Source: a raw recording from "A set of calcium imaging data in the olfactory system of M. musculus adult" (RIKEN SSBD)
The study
Two-photon GCaMP imaging of sensory neuron cell bodies, their axon terminals in olfactory bulb glomeruli, and mitral/tufted cells in living mice, comparing activity during nasal airflow (natural breathing, artificial sniffing or continuous flow) and during odors at several dilutions.

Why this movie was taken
It is one odor trial of the collection, in a tracheotomized mouse on artificial sniffing (one cycle per 0.6 s, inferred). GCaMP3 (brighter when calcium rises) reports mitral/tufted cells, inferred to be dendrites in glomeruli. Odor: butyric acid 1:100 (inferred from the file label) for 12 s; onset is not recorded, inferred at about 55 s, so offset would be about 67 s. Both panels show the same 334 x 24 µm strip. Top: gray fluorescence, fixed contrast, lightly smoothed. Bottom: blurred dF/F against the 48-53 s mean; black no change, red +30%, yellow +80%, white +150% or more, blue -25%, cyan -50%. Frames are 0.099 s apart, each the mean of 3 scans, covering 48.0-75.8 s of an 81 s recording. No motion or bleaching correction; no breathing trace.

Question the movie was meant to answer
Does mitral/tufted cell calcium signal change around the odor period, and if so where, when and in which direction?

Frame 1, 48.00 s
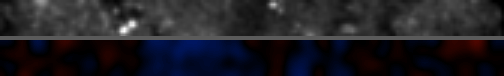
Mitral and tufted cells, the output neurons of the olfactory bulb, probably fill this strip with their apical dendritic tufts. Each tuft normally branches within one glomerulus, where axons of sensory neurons sharing one odorant receptor release glutamate onto it. Periglomerular and short-axon cells, along with granule cells deeper down, can inhibit these outputs, so an odor may raise or lower their firing. GCaMP3 reports the calcium that enters with spikes and synaptic depolarization, smoothed over some hundreds of milliseconds. Airflow alone can also drive the circuit, because many sensory neurons respond to mechanical stimulation, so artificial sniffing sets a rhythmic background on which butyric acid must act.

At 48 s, about 7 s before the inferred odor onset, the tissue is in this background state. Broad patches of moderately fluorescent neuropil separated by darker gaps fit three or so neighbouring glomeruli; the few small bright spots could be indicator-rich processes or cell bodies, and brightness alone does not show activity. Calcium signal is modestly below its baseline mean across the patch next to the paired bright spots, and slightly above it near one end of the strip. That coherent dip may be a trough between sniff-driven responses in one glomerulus, but a single frame cannot separate this from slow drift or noise.

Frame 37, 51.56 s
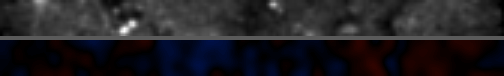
Mitral and tufted dendrites already beat weakly with the artificial sniffs, with no sustained calcium response before the inferred odor. In the glomerulus-like patch beside the paired bright spots, calcium rises a few percent above its mean and falls a few percent below it about every 0.6 s. The far-end patch beats at the same interval, mostly peaking 4–8% above its mean, and the opposite end follows more weakly. The low signal at 48 s therefore fits a trough between sniff-driven responses. The likely driver is airflow: in other work, bulbar rhythms locked to breathing are traced mainly to sensory neurons that respond to pressure [PMC8007577].

Dendrites in a narrow zone beside the far-end patch also flare once, to about 12% near 50.2 s, for less than half a second. Their neighbours do not share a flare of that size, so a few cells there probably fired a spontaneous burst.

The neuropil and bright processes keep their layout to within a fraction of a micrometre, so gross tissue movement is an unlikely source. These small beats are the level that an odor response must exceed.

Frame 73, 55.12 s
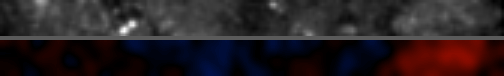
The mitral and tufted dendrites in the glomerulus-like patch at the far end fire one of their larger sniff-locked beats, and it is still open whether butyric acid has begun to act. Their calcium signal falls to about 7% below its mean near 54.1 s, barely exceeds the mean at 54.4 s, then peaks near 14% at 55.0 s and stands at about 12% now across almost the whole patch. That peak comes one 0.6 s sniff after the last, where the background rhythm predicts it, and only modestly exceeds the 10% beat at 52.0 s. Beats of 10–13% also precede the odor response in other trials of this same field, so a strong airflow-driven burst is enough to explain it, although a first trace of odor could add to it.

The rise stops near the patch border, as expected if sensory axons sharing one receptor release glutamate onto dendrites that spread excitation within their own glomerulus. The patch beside the paired bright spots is about 3% low, within its usual trough, so lateral inhibition is not shown. An odor response should exceed these beats clearly and persist over later sniffs.

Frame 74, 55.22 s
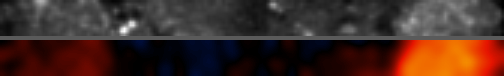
The mitral and tufted dendrites at the far end are now strongly active: within 0.1 s their calcium signal climbs from about 12% to about 50% above baseline, far beyond any earlier sniff beat, and the raw neuropil brightens in place. An odor response has therefore begun. Nearly the whole patch rises together, as expected if sensory input from one inhalation drives a synchronous burst across sister cells. In other work, glutamate acting beyond its synapses [PMC6709216] and gap junctions between tufts [PMC3459005] help recruit them together. GCaMP3 lags spikes, so the burst probably began slightly earlier.

The patch at the opposite end now rises too, by about 5–12%, up to a sharp border just short of the paired bright spots. It may be a second, later or weaker glomerulus, perhaps because its receptor is less sensitive to butyric acid, but one frame does not confirm this. The patch between them stays slightly low, within its usual sniff trough, so the excitation is local so far and inhibition remains unproven. This argues against strip-wide brightening or focus drift.

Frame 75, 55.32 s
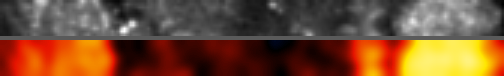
Excitation now recruits mitral and tufted dendrites at three main sites. In the far-end glomerulus, calcium signal nearly doubles again to about 95–105% above baseline. At the opposite end it jumps from about 9% to about 50%, confirming the second response I had left open, and its sharp border still holds. A narrow neuropil zone beside the far-end patch, nearly flat 0.1 s ago, reaches about 50% and brightens in the raw signal too. It has its own peak across a dimmer gap, so blur from its neighbour is not enough to explain it; it may be the edge of another glomerulus or a dendrite bundle.

The far end leads the other sites by about 0.1 s, and the same lead appears in three other trials of this field. It could reflect receptor sensitivity, input strength or local inhibition during one inhalation, although weaker responses also cross detection later.

The patch beside the paired bright spots joins weakly, moving from about −2% to 10% above baseline, more than its pre-odor beats. Its signal is lowest next to the active opposite end and larger further in, so scattered light poorly explains it. This argues against early inhibition there.

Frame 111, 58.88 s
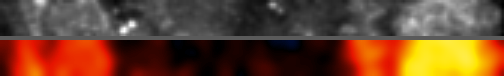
Mitral and tufted dendrites fire with every artificial sniff while butyric acid is presumably present, and the far end passes from a fused burst to separate beats. Its calcium reaches about 150% above baseline, the top of the measurable range, from 55.5 to 56.7 s. Later beats then peak lower, near 120% by 58.4 s, and the signal drains to 57% between sniffs; at 58.9 s it is on its next upstroke. The narrow zone peaks near 115% and falls to beats of about 80%. The opposite end peaks near 90%, then keeps beating between roughly 40% and 80%.

Dendrites in the dim neuropil beside the narrow zone respond only briefly: about 30% at 55.7 s and 45% at 56.3 s, then 10% or less. Other trials of this field repeat such an early surge, so it is probably a genuine transient recruitment. Sensory neuron adaptation, presynaptic inhibition of their terminals and local GABA release could all curb the early burst, but this signal cannot separate them.

The patch beside the paired bright spots is also excited on each sniff, by 15–19%, and returns to near baseline between them, so inhibition remains unshown.

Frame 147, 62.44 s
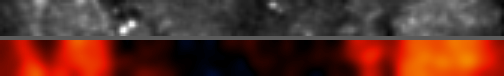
Adaptation differs between glomeruli while butyric acid is presumably still flowing. In the far-end glomerulus, mitral and tufted dendrites fire weaker bursts with each sniff: calcium peaks fall from about 105% above baseline to 80%, and troughs from 57% to 37%. The narrow zone's peaks fall from about 70% to 50–55%. The opposite end barely changes, with peaks easing from about 76% to 67% and troughs near 30–35%, which argues against bleaching or a uniform loss of sensitivity across the strip. Because peaks and troughs decline together, sniff phase cannot explain the loss.

Probably the most strongly driven sensory axons adapt or depress more, or GABA curbs their release and the dendrites locally. In other work, glutamate input to these dendrites adapts in some glomeruli, often more at higher odor concentration [PMC8059884]. A falling odor concentration could also spare an input that is still near saturation.

The opposite end contains two active lobes around a persistently weaker wedge, so it may hold two glomeruli or two dendrite groups rather than one. The middle patch still rises about 10–12% with each sniff and returns to baseline between them, so sustained inhibition there is not shown.

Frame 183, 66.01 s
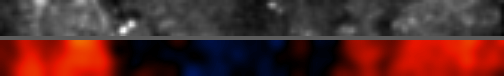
Mitral and tufted dendrites in the far-end glomerulus keep adapting slowly while butyric acid is presumably still present. Their sniff-driven calcium peaks fall from about 77% above baseline to 70%, and the troughs from 37% to just under 30%. The narrow zone falls from about 50% to 40% at its peaks. The opposite end changes little, beating between about 30% and 65–70%, and its stronger lobe now peaks as high as the far end. Two responses that first differed widely have therefore nearly converged, so the relative pattern sent to the cortex is probably changing under one odor, although calcium is only an indirect measure of spiking.

The two ends do not peak together: the far end leads the opposite end by about 0.1 s in each sniff. With sizes now similar, a late detection of the weaker signal no longer explains this, so its excitation probably arrives earlier in the cycle.

The middle neuropil still gains up to 6–9% with each sniff and returns to about baseline, sinking a few percent below only in patches. Its average stays above baseline, so lateral inhibition is not shown there.

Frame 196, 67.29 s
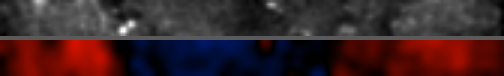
Mitral and tufted dendrites still fire with each artificial sniff, riding on the sustained odor response. Far-end calcium climbs from about 30% above baseline to nearly 70% at 66.2 s, falls back to just under 30%, then rebounds to 67% at 66.8 s. The opposite end swings between about 28% and 60%, peaking 0.1 s later in both cycles, perhaps because its sensory input arrives later in the inhalation. The narrow zone follows, peaking at 34–38%.

Successive beats are almost equal in size, so adaptation has become slow by now. The middle neuropil beside the paired bright spots also cycles, reaching 8–9% above baseline at the peaks and about baseline between them, which argues against sustained inhibition or simple bleaching.

By 67.3 s both ends drop to about 15–18% and the middle to about −5%, below every trough since the odor response began. The far end would by now be nearing its next peak. That may reflect odor ending or a delayed cycle; the next inhalation should tell.

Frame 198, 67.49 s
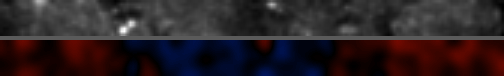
Mitral and tufted dendrites have probably lost their odor drive: where the sniff rhythm predicts another rebound, their calcium keeps falling. The last far-end peaks came at 66.2 and 66.8 s, so the next was due near 67.4 s. Instead the far end falls from about 15% to 13%, then 8% above baseline, and the opposite end from about 18% to 6%, while the raw neuropil dims in place. Both are far below the earlier troughs of nearly 30%. This favors odor ending over a delayed cycle, and fits the inferred offset near 67 s, although a weak inhalation is still possible.

Both ends fade smoothly within a few tenths of a second, as expected if firing has nearly stopped and calcium is being cleared and released from GCaMP3. Loss of glutamate input could explain this without extra inhibition. The middle neuropil sits a few percent below baseline, having lost its odor-driven beat as well, so it too was probably being excited rather than inhibited by the odor.

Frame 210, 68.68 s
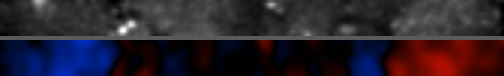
Mitral and tufted dendrites now diverge after the probable odor offset. In the far-end glomerulus, calcium falls just below baseline by 67.9 s, rebounds to about 15% at 68.1 s, returns to baseline by 68.5 s, then reaches about 15% again now. These peaks are one sniff apart, with the beat expected near 67.4 s missing. So firing did not simply stop, as I suggested. The same glomerulus beat with airflow before the odor, usually by less than 10%, so the drive may be airflow returning after the odor; residual butyric acid could add to it.

The opposite end instead sinks steadily from about 6% above baseline to 11% below, and nearly 15% in its stronger lobe, without a rebound. Its own small pre-odor beats are missing too. This undershoot suggests loss of background firing, perhaps through lingering GABA inhibition, adapted sensory axons or afterhyperpolarization. The narrow zone beside the far-end glomerulus also dips, to about −8%.

The middle neuropil sits about 3–5% low and returns to baseline with this beat, as it did between sniffs before the odor, so this is sniff-locked recovery rather than release from inhibition.

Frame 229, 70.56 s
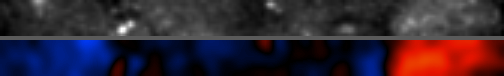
Mitral and tufted dendrites in the far-end glomerulus regain a strong sniff rhythm after the probable odor offset. Calcium in their most active part peaks near 18% above baseline at 68.8 s, reaches only about 14% at 69.4 s, then climbs to about 30% at 70.0 s and 37% now, falling close to baseline between beats. The raw neuropil brightens and dims in place; a tissue shift of about 1.6 µm near 69.6 s makes that trough less certain, but the one at 70.3 s confirms the pattern.

Simple washout of residual butyric acid should shrink the beats, so their growth weakens that explanation. Timing does too: during odor this glomerulus peaked about 0.14 s earlier in the sniff than before odor, and it has now returned to the pre-odor timing. Airflow-driven input, amplified as sensory axons recover from adaptation or as local GABA inhibition lifts, fits better, though neither is measured.

The opposite end stays about 12% below baseline through every beat, and the narrow zone bordering the far-end glomerulus about 8%. Such steady suppression, with the sniff beat itself nearly gone, suggests reduced firing in these dendrites. The middle neuropil keeps a weak beat around a mean 3–4% below baseline.

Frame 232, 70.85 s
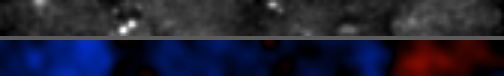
Mitral and tufted dendrites in the far-end glomerulus are relaxing between sniff-driven bursts. Calcium in their most active part falls from about 37% above baseline to 30%, then just over 20%, and now about 13%, while the rest of the tuft drops from 27% to about 7%. Signal falls by about two thirds within 0.3 s, and the raw neuropil dims in place, as expected when glutamate input pauses and calcium is pumped out. The most active part keeps the highest signal, probably because more calcium entered there.

The opposite end stays about 12% below baseline and the narrow bordering zone about 9% below. Because GCaMP3 can follow calcium this quickly, a dip lasting over two seconds is unlikely to be indicator lag; reduced background firing still fits.

This beat is several times larger than those before the odor, and baseline already averages those earlier beats. More than a simple return to the earlier rhythm is therefore needed. Rebound excitability, lingering odor or stronger airflow drive remain possible.

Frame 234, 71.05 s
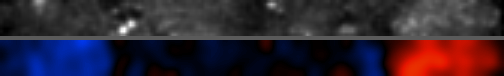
Mitral and tufted dendrites in the far-end glomerulus fire the next sniff-driven burst. Calcium in their most active part barely lifts, from about 13% to 15% above baseline at 70.95 s, then jumps to about 33% within 0.1 s. The rest of the tuft reaches roughly 23%, and the raw neuropil brightens in place. The rise is faster than the preceding decay, as expected when a synchronous glutamate volley opens calcium entry that pumps then clear more slowly. It comes about 0.5–0.6 s after the last burst, so the rhythm continues about 4 s after the probable odor offset without obvious fading. That further weakens simple washout, though airflow drive and rebound excitability remain unseparated.

The opposite end stays 12–14% below baseline and the narrow bordering zone about 7% below, so this inhalation does not visibly recruit them. The middle neuropil rises from about −6% to −2%, at the sniff interval it has kept since before the odor, so it probably takes a weak share of the beat.

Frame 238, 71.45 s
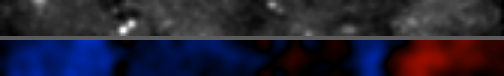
Mitral and tufted dendrites in the far-end glomerulus complete another sniff-driven burst. Calcium in their most active part peaks near 44% above baseline at 71.15 s, eases to 36% at 71.25 s, then falls to about 17%; the rest of the tuft drops from 33% to roughly 10%. The peak comes 0.59 s after the last, matching one artificial sniff, and is somewhat larger, so the drive is still not fading. Because each beat decays within about 0.3 s, every inhalation probably brings a brief new glutamate volley.

The middle neuropil weakly follows, lifting to about baseline at 71.15–71.25 s; beside the paired bright spots it then sinks to about −6%. The narrow bordering zone lies closer to the active glomerulus yet stays 7–10% below baseline with almost no beat, so scattered light poorly explains this and weak sniff-locked input is more likely. The opposite end remains about 12% below baseline, still unrecruited.

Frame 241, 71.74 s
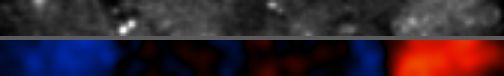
Mitral and tufted dendrites in the far-end glomerulus fire again on the next sniff, about 4.7 s after the probable odor offset. Calcium in their most active part bottoms out near 15% above baseline at 71.55 s, jumps to about 31% within 0.1 s, then reaches 38%. The rest of the tuft climbs from about 9% to 20%, then 29%, and the raw neuropil brightens in place. Both regions start together, as expected of one glutamate volley shared by sister dendrites.

This level comes one sniff after the last peak and is slightly lower than its 44%. One beat cannot show whether growth has stopped, partly because sampling every 0.1 s can miss the top of so brief a peak; the drive has clearly not faded.

The middle neuropil again lifts from about −6% to around baseline. Repetition favors weak sniff-locked input over flicker. The opposite end stays about 12% and the narrow bordering zone about 8% below baseline, so their suppression outlasts this inhalation too.

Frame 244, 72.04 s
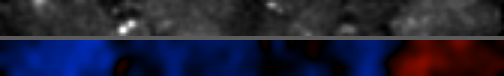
Mitral and tufted dendrites in the far-end glomerulus switch off between sniffs again. Calcium in their most active part was already at its peak, near 38% above baseline at 71.74 s; it eases to about 32% at 71.84 s, then falls to roughly 21% and 13%, while the rest of the tuft drops from 29% to about 8%. The raw neuropil dims in place, as expected when the glutamate volley ends and calcium is cleared. Peak and decay both run slightly below the values one sniff earlier, so the beats may have begun to weaken, but one cycle cannot establish that.

The middle neuropil follows for a third beat, sinking from around baseline to about −7%. Between it and the far end, the narrow bordering zone stays suppressed with almost no beat, which argues against scattered light and favors weak sniff-locked input. Sideways tissue movement at the sniff rate is only about 0.1 µm, too small to dim a whole patch easily, although movement in depth could mimic it. The opposite end, 12–13% below baseline, and the narrow zone, 8–11% below, remain suppressed.

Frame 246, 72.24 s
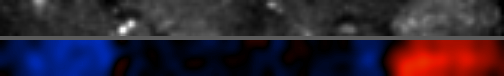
Mitral and tufted dendrites in the far-end glomerulus fire with another sniff, about 5 s after the probable odor offset. Calcium in their most active part barely lifts, from about 13% to 16% above baseline at 72.14 s, then jumps to just over 30%; the rest of the tuft leaps from under 10% to about 23%, and the raw neuropil brightens in place. This steep rise comes 0.6 s after the previous one and reaches the same level at the matching moment, so the weakening I suggested is not supported at this phase; the peak is still to be seen.

The middle neuropil lifts for a fourth beat, from about −7% to near −2%, and starts by 72.14 s, slightly before the far-end jump. That argues further against scattered light, though movement of the tissue in depth with airflow remains possible. The opposite end stays about 13% below baseline and the narrow bordering zone 8–10% below, so suppression persists in both.

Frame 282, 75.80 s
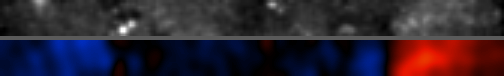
Mitral and tufted dendrites in the far-end glomerulus stay active almost 9 s after the probable odor offset. Their sniff-driven bursts keep growing for several more cycles: calcium peaks in the most active part rise from about 45% above baseline at 72.3 s to 62% at 74.1 s, then ease to 53% by 75.3 s. Troughs rise from about 13% to the low 20s. The rest of the tuft peaks at roughly 80–85% of that level throughout, so activity does not become more concentrated; the difference between the two is only larger at troughs, as now.

The beats keep the timing within the sniff that they had before odor, not the earlier timing seen during odor, which favors airflow as the driver and heightened responsiveness over lingering butyric acid.

The opposite end remains about 12% below baseline and the narrow bordering zone about 9%, both with almost no beat. Such persistence makes brief afterhyperpolarization unlikely to be sufficient. In other work, suppressed mitral and tufted calcium nearly always came with reduced glutamate release [PMC8059884], so weaker drive is a good candidate beside prolonged inhibition. Bleaching is unlikely, because the drop finished within about two seconds of offset and then held flat. The middle neuropil keeps its weak beat. Opposite aftereffects therefore outlast the odor in different glomeruli.

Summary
Mitral and tufted cells receive glutamate from sensory axons in glomeruli, under local GABA control; GCaMP3 reports the resulting calcium. From 48 to 55.1 s their dendrites beat weakly with the 0.6 s artificial sniffs, mostly by less than 10%. From about 55.2 s the far-end glomerulus, then 0.1 s later the opposite end and a narrow zone beside the far-end patch, became strongly active. The far end reached 150% above baseline, the top of the range, from 55.5 s, while the other two sites peaked at about 90–115%.

Every site beat with each sniff throughout the odor. Far-end peaks declined to about 67% by 66.8 s, while opposite-end peaks eased only from about 80–90% to 60%. The middle neuropil rose weakly with each sniff, from 15–19% early to 8% late. From 67.3 s calcium fell everywhere, probably because the odor ended. By 68.1 s the far end was beating again, and its beats grew to 62% at 74.1 s in the most active part before easing. The opposite end sank about 12% below baseline and the narrow zone about 9%, and both nearly lost their sniff beat.

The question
Yes, calcium changes around the inferred odor period. It rises at both ends and in the narrow zone from 55.22–55.32 s, keeps beating above baseline through 66.9 s, and falls by 67.49 s. The middle responds weakly, also upward, so strong excitation is local. Afterward the direction differs: the far end is raised, while the opposite end and narrow zone are reduced (71.45 and 75.80 s). Three other butyric acid trials of this field show the same sequence, one with onset about 0.9 s later.

The movie answers where and in which direction clearly, but when and why only partly. Odor timing is inferred, breathing was not recorded, and there is no air-only control. No inhibition during odor is seen: the middle averages slightly above baseline.

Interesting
1. Opposite aftereffects: the opposite end and narrow zone switch from excitation to suppression, while the far end beats more strongly than before odor. I am confident of the pattern, which repeats across trials, but not of the cause. Prolonged GABA inhibition or reduced glutamate drive could quiet some glomeruli. In anesthetized rats, blocking the olfactory nerve barely changed background firing in the bulb [PMC3166066], so adapted sensory input alone may not suffice. Air-only trials, glutamate imaging and local GABA-receptor block would test it.

2. Sniff timing: far-end beats peak about 0.14 s earlier in the cycle during odor, then return to their pre-odor timing even as they grow. That separates odor-driven from probably airflow-driven firing and weakens lingering odor as the cause of the aftereffect. I am fairly sure, because all four trials agree, although no breathing trace exists. Recording airflow would settle it.

3. Unequal adaptation: the strongest response declines far more than the opposite end, and their peaks nearly converge, which might even out the glomerular code. I am fairly sure of the pattern. Measuring odor concentration and imaging sensory terminals alongside the dendrites at several dilutions would separate the causes.

